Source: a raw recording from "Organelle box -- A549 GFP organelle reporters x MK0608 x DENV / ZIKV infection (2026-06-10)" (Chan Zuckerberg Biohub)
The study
Live A549 human lung adenocarcinoma cells carrying one GFP organelle marker and one mCherry virus reporter are filmed with or without dengue or Zika virus, in DMSO or MK-0608, an inhibitor of viral genome replication.

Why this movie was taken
It is one of 16 fields of the Zika-infected, DMSO (vehicle) condition; the other conditions with this marker are uninfected with DMSO, uninfected with MK-0608 (30 uM) and Zika with MK-0608. Top left: GFP-SEC61B (endoplasmic reticulum). Top right: label-free phase, one plane. Bottom left: mCherry pAL17, a ZIKV translocation sensor; from general knowledge, not the record, such sensors are ER-anchored and designed to enter the nucleus when cut by the viral protease. Bottom right: merge, GFP green, mCherry magenta. Spinning-disk confocal, 0.352 µm per pixel. Four frames, at 0, 6, 12 and 18 h after the first; filming began a few hours after virus addition, dose not given. GFP is a maximum projection that may not span the full cell depth. Fluorescence is reduced in size, gamma 0.7, and bright parts can saturate; bleaching, drift and focus are uncorrected. Cells can move, divide or detach unseen between frames. Nobody chose this recording for what it shows.

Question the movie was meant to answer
In Zika-exposed, vehicle-treated cells, do the distribution of the sensor, the appearance of the ER marker and the cells themselves change over 18 h, and if so, when and in which cells?

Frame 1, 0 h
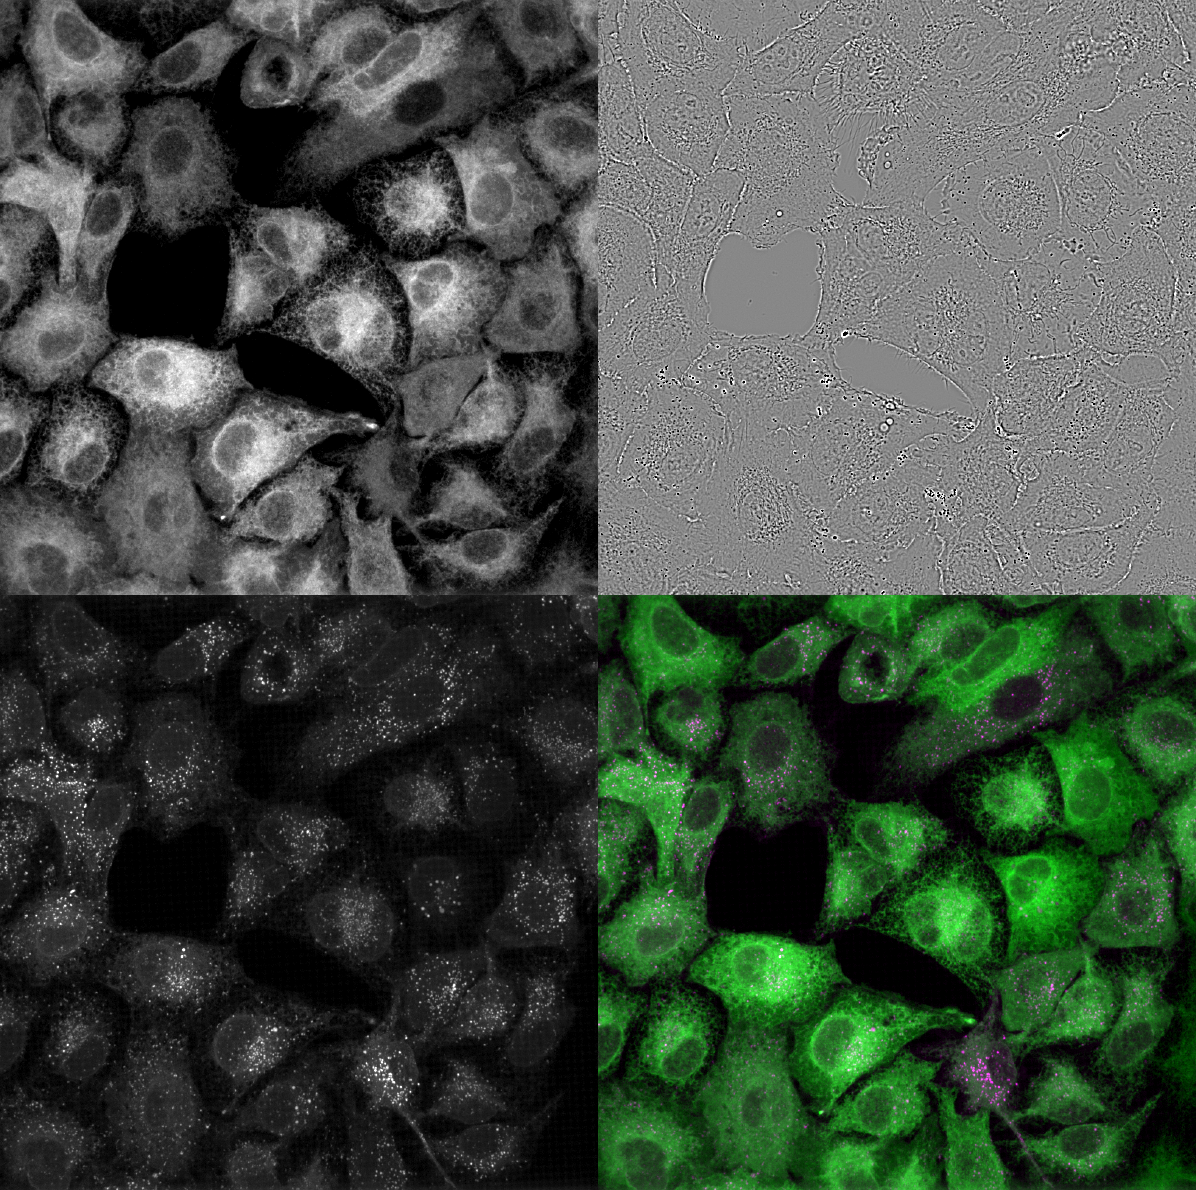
These A549 lung epithelial cells carry the machinery Zika virus takes over. SEC61B is a subunit of the ER channel that passes new proteins into or across the membrane, so its GFP fusion marks the organelle where, as known from other work, flaviviruses translate their polyprotein and fold membranes into replication compartments. The viral protease NS2B-NS3 cuts that polyprotein on the ER's cytosolic face. The sensor exploits this: cutting should free mCherry from its ER anchor and let it enter the nucleus. With only vehicle present, replication is free to proceed, and the film asks which cells show it and when.

For now the ER looks ordinary: it wraps each nucleus as a continuous envelope, is dense beside it, and thins into a fine peripheral network. Marker level varies between cells, probably reflecting expression. The sensor shows as a faint cytoplasmic haze with many bright puncta, often near the nucleus, and no nucleus clearly stands out above its cytoplasm. The puncta may be endolysosomes holding acid-resistant mCherry, or sensor aggregates; they need not mean infection. One slender cell with little SEC61B has especially bright puncta. The cells are spread in a nearly closed sheet with a few gaps, so infection, if begun, has produced no obvious response yet.

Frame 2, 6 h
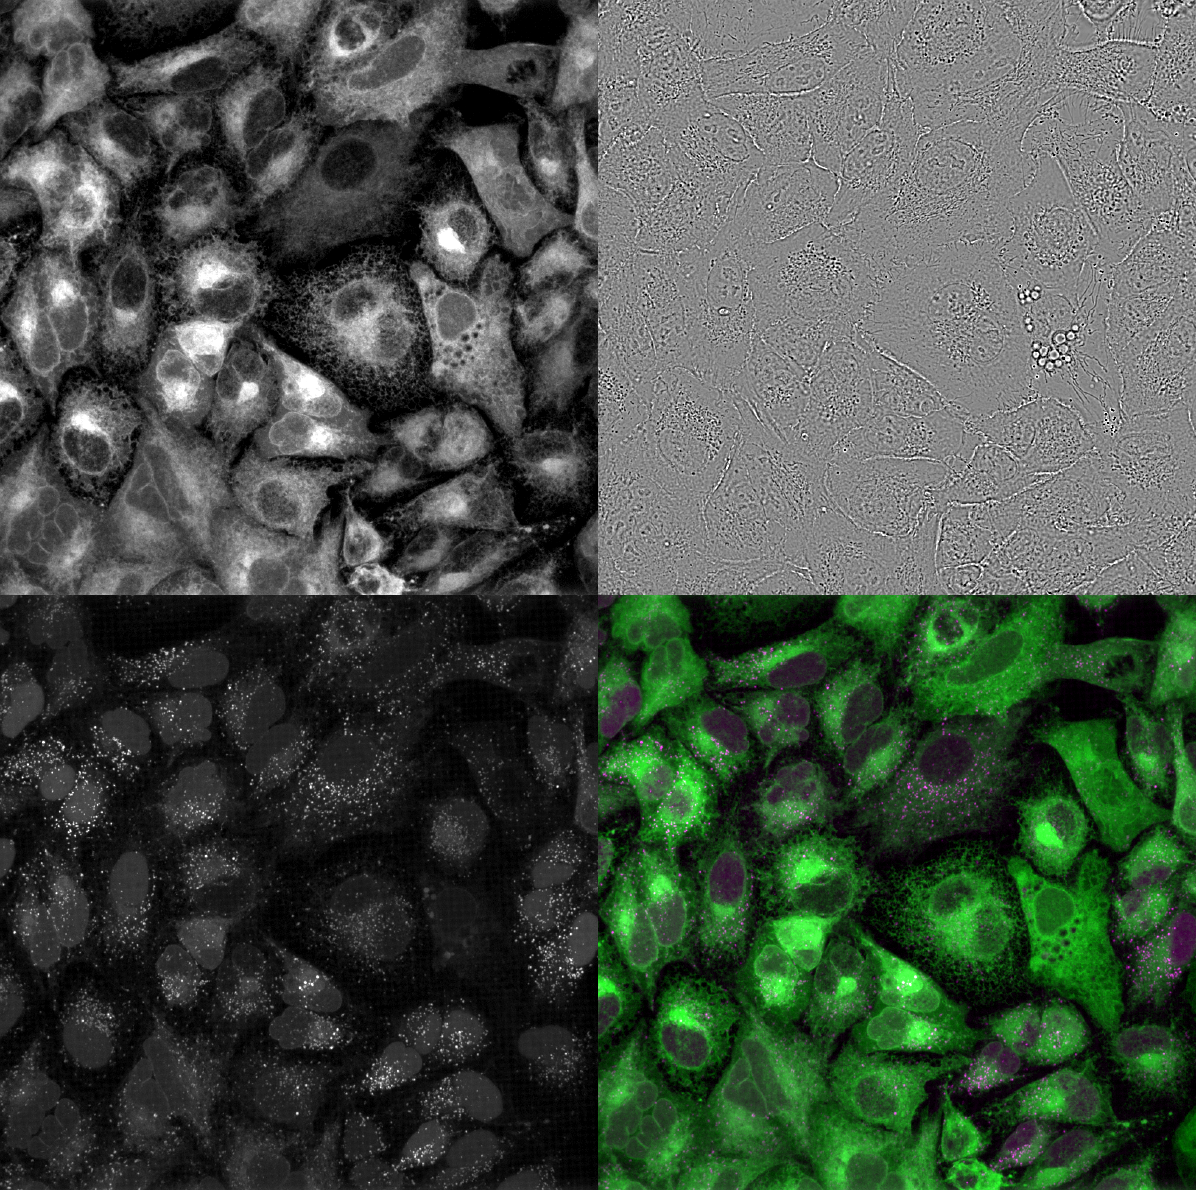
Zika's protease now appears active in many cells. Sensor mCherry fills numerous nuclei above their cytoplasm, as expected once NS2B-NS3 frees it from the ER, though this field alone cannot exclude other causes of release. Bright puncta persist beside both filled and unfilled nuclei, so they are a poor guide to cleavage.

The ER has reorganized too. In many cells SEC61B is concentrated in a compact mass against one side of the nucleus, which is often indented or lobed there. In other flavivirus infections, replication membranes gather in such a zone; here they are probably crowding the ER and pressing on the nucleus. Mass and nuclear signal do not match perfectly, and six-hour sampling hides which came first.

Infection looks uneven: the large cell with an open peripheral network lacks both signs clearly. Its neighbour holds round, refractile bodies that exclude SEC61B, either vacuoles or lipid droplets, without obvious nuclear sensor. Cells have closed the central gaps, so the sheet remains attached and motile.

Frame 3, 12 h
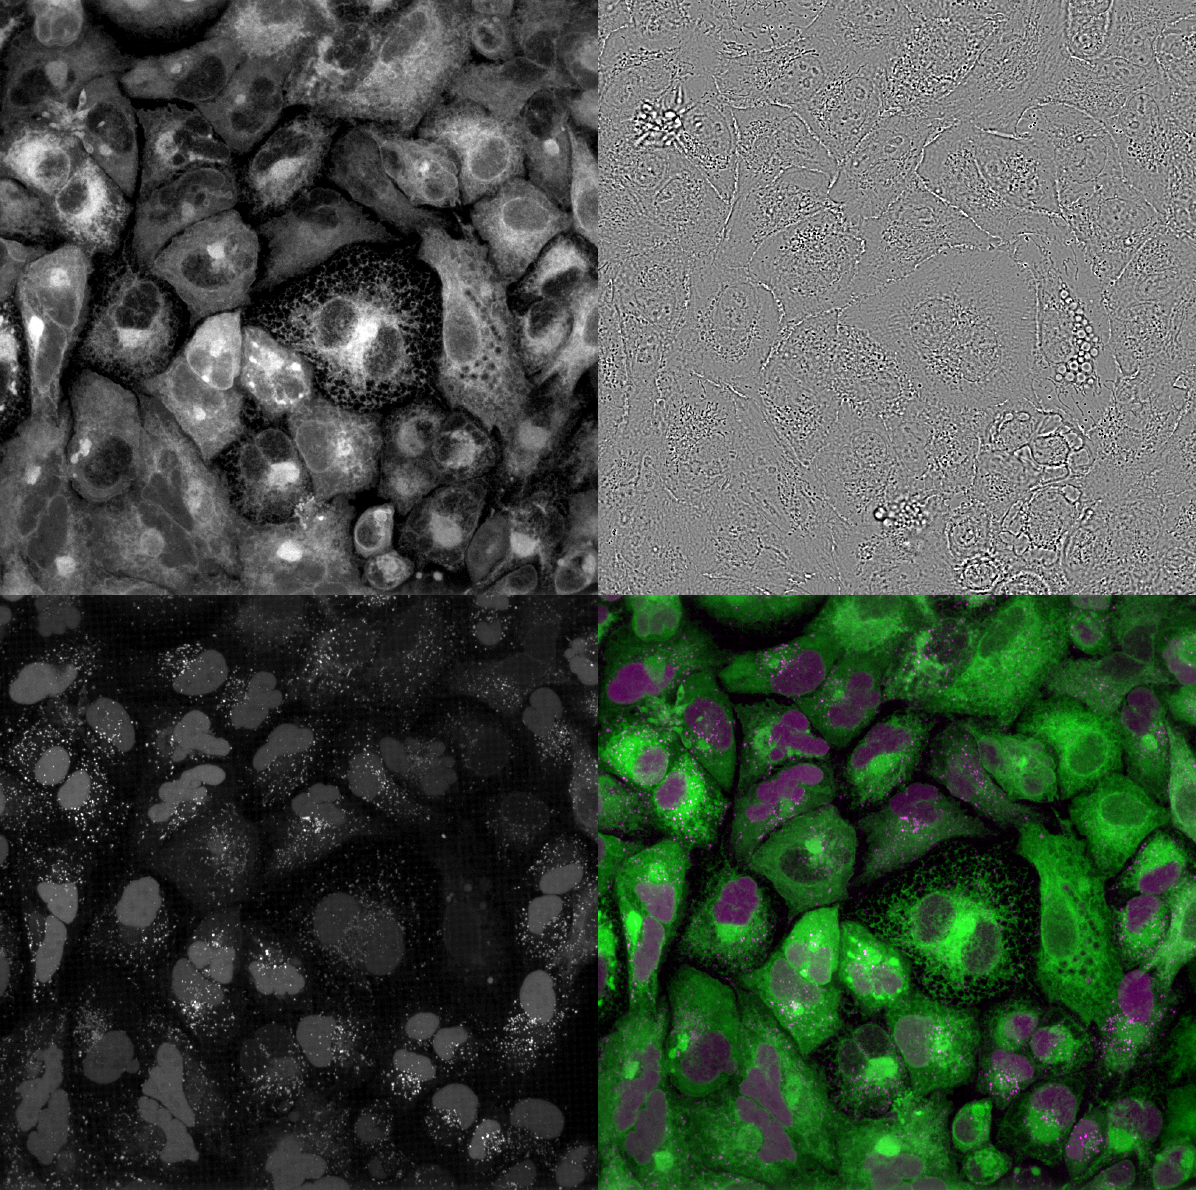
Protease activity appears to have spread and accumulated: sensor mCherry now fills about twice as many nuclei as at 6 h, and more strongly, and many are deeply lobed. Nuclear mCherry can build up as cleavage continues, so its brightness reports history as well as current activity.

The large binucleate cell with the open network, which lacked clear signs at 6 h, now shows weak but even sensor in both nuclei. The dense SEC61B between them is not new: this cell had a bright zone there from the start, so only its sharper, brighter form counts as change. Its peripheral ER has coarsened into a mesh around round gaps, perhaps vacuoles or swollen organelles. This suggests later or slower infection. Elsewhere the ER masses are often compact and sharply bounded, and one cell holds several separate clumps, so remodelling continues.

Some cells keep smooth nuclear envelopes without a mass and show little nuclear sensor. The droplet-bearing cell has almost no mCherry anywhere, so its dark nucleus cannot exclude infection. Small rounded cells, bleb-like outlines around a few attached cells, and refractile clusters of SEC61B-bearing fragments lying on the sheet suggest injury in places; the fragments are probably remains of cells that broke up. Most cells remain spread.

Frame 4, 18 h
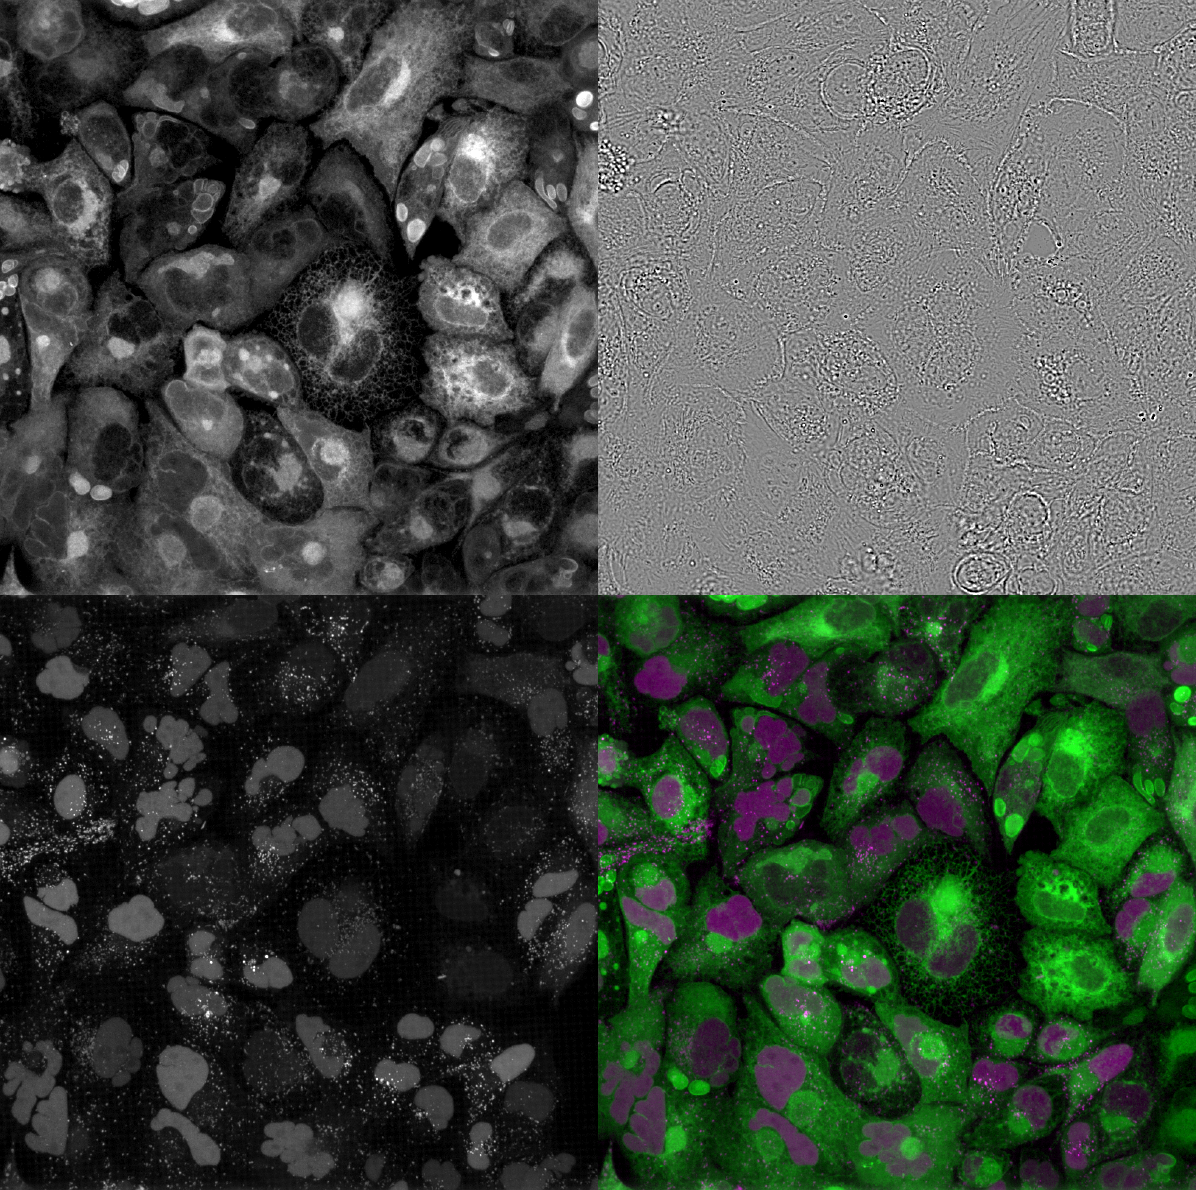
Infection now shows less as new sensor-positive cells than as deeper remodelling of those already positive. Many mCherry-filled nuclei have become flower-like, with several lobes, while perinuclear SEC61B masses persist and often look rounder. The cytoplasmic sensor haze has meanwhile dimmed to roughly half its starting level, which fits anchored sensor being used up, though reduced synthesis could add to it. Several cells also hold smooth, oval bodies with sharp SEC61B rims, some filled, often near the cell edge and about 6-9 µm long. These are probably dilated or stacked ER, far larger than single replication vesicles; light microscopy cannot show whether they contain virus.

The binucleate cell has contracted slightly, and its dense ER has shifted to one side of the nuclei. Its round peripheral gaps are now a finer mesh, which weakens the idea of lasting vacuoles. Its nuclear sensor remains modest.

The droplet-bearing cell has probably divided: two smaller cells occupy its place, both with refractile bodies, SEC61B-free holes and very little mCherry. That fits little or no infection, but the weak sensor cannot settle it.

A small gap and some rounded cells suggest local injury. Yet a pair of small, sensor-positive cells that were edged by blebs at 12 h is still attached and no longer clearly blebbed, so that blebbing did not lead to loss within six hours. Most of the sheet remains attached at 18 h.

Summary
Flaviviruses translate their polyprotein and copy their genome on ER membranes. The sensor should report this by releasing mCherry to the nucleus when NS2B-NS3 cuts it. At 0 h, SEC61B marked an ordinary ER, and the sensor was haze and puncta without clear nuclear enrichment. By 6 h many nuclei held mCherry, and SEC61B had gathered into dense masses beside often indented nuclei. By 12 h about twice as many nuclei were filled, more strongly, and many were lobed. A large binucleate cell, without clear signs at 6 h, now had weak nuclear sensor; its ER had been dense between the nuclei from the start. By 18 h few further nuclei had filled, the cytoplasmic haze had dimmed to about half, some nuclei were flower-like, and several cells contained SEC61B-rimmed oval bodies. Probably, infected cells progressively reorganized their ER as cleaved sensor accumulated, and the crowded membranes may have deformed their nuclei. In Zika-infected A549 cells, replication membranes and modified ER are known to cluster at the microtubule-organizing centre beside the nucleus (PMC13288479). Responses stayed uneven: some cells kept smooth nuclei and little nuclear sensor. Despite some rounding, cell fragments and a small gap, most cells remained attached.

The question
Yes, all three change. Nuclear sensor and ER masses are absent or unclear at 0 h, evident in many cells at 6 h, and stronger at 12 h. At 18 h lobing is deeper and oval ER bodies are conspicuous. The binucleate cell's nuclear sensor rises between 6 and 12 h. The droplet-bearing cell and its probable daughters never show clear nuclear sensor, but their mCherry is too faint to exclude infection. Comparison fields support viral replication as the cause. A second Zika-vehicle field from the same well follows the same course. One uninfected field with vehicle and one with MK-0608 show almost no filled nuclei and no comparable compact ER masses at any time. In two Zika fields with MK-0608 the response is late: few or no filled nuclei through 6 h, some in one field at 12 h, and many in both at 18 h, with ER masses. The drug therefore delays rather than abolishes the signal here. These are few fields from single wells. Six-hour gaps prevent exact onset times and most cell tracking, and loss of cells cannot be measured.

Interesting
First, nuclei become flower-like, often around an ER mass. Membrane crowding may push on them, or the lamina or cytoskeleton may weaken. Occasional lobed nuclei also occur in the uninfected vehicle field, so lobing alone is not a mark of infection. I am confident of the lobing, not its cause. Frequent imaging with lamin and microtubule labels, plus microtubule disruption, could separate these.

Second, smooth SEC61B-rimmed bodies about 6-9 µm long are conspicuous at 18 h. One slender cell that holds them has dim sensor overall, but its nucleus is still well above its cytoplasm, so it is probably infected too. Similar bodies appear in the other Zika-vehicle field and not in the uninfected fields examined, which ties them to infection. They could be dilated cisternae, stacked membranes or ER stress inclusions, and whether they hold virus is unknown. Correlative electron microscopy, with dsRNA and NS3 staining, could identify them.

Third, the droplet-bearing cell apparently divided between 12 and 18 h, leaving two cells with refractile bodies. It may have escaped infection, or infection may not have blocked division. Division is likely, infection status unknown. Lipid dye, faster tracking and endpoint viral RNA staining would test whether droplet content predicts susceptibility.

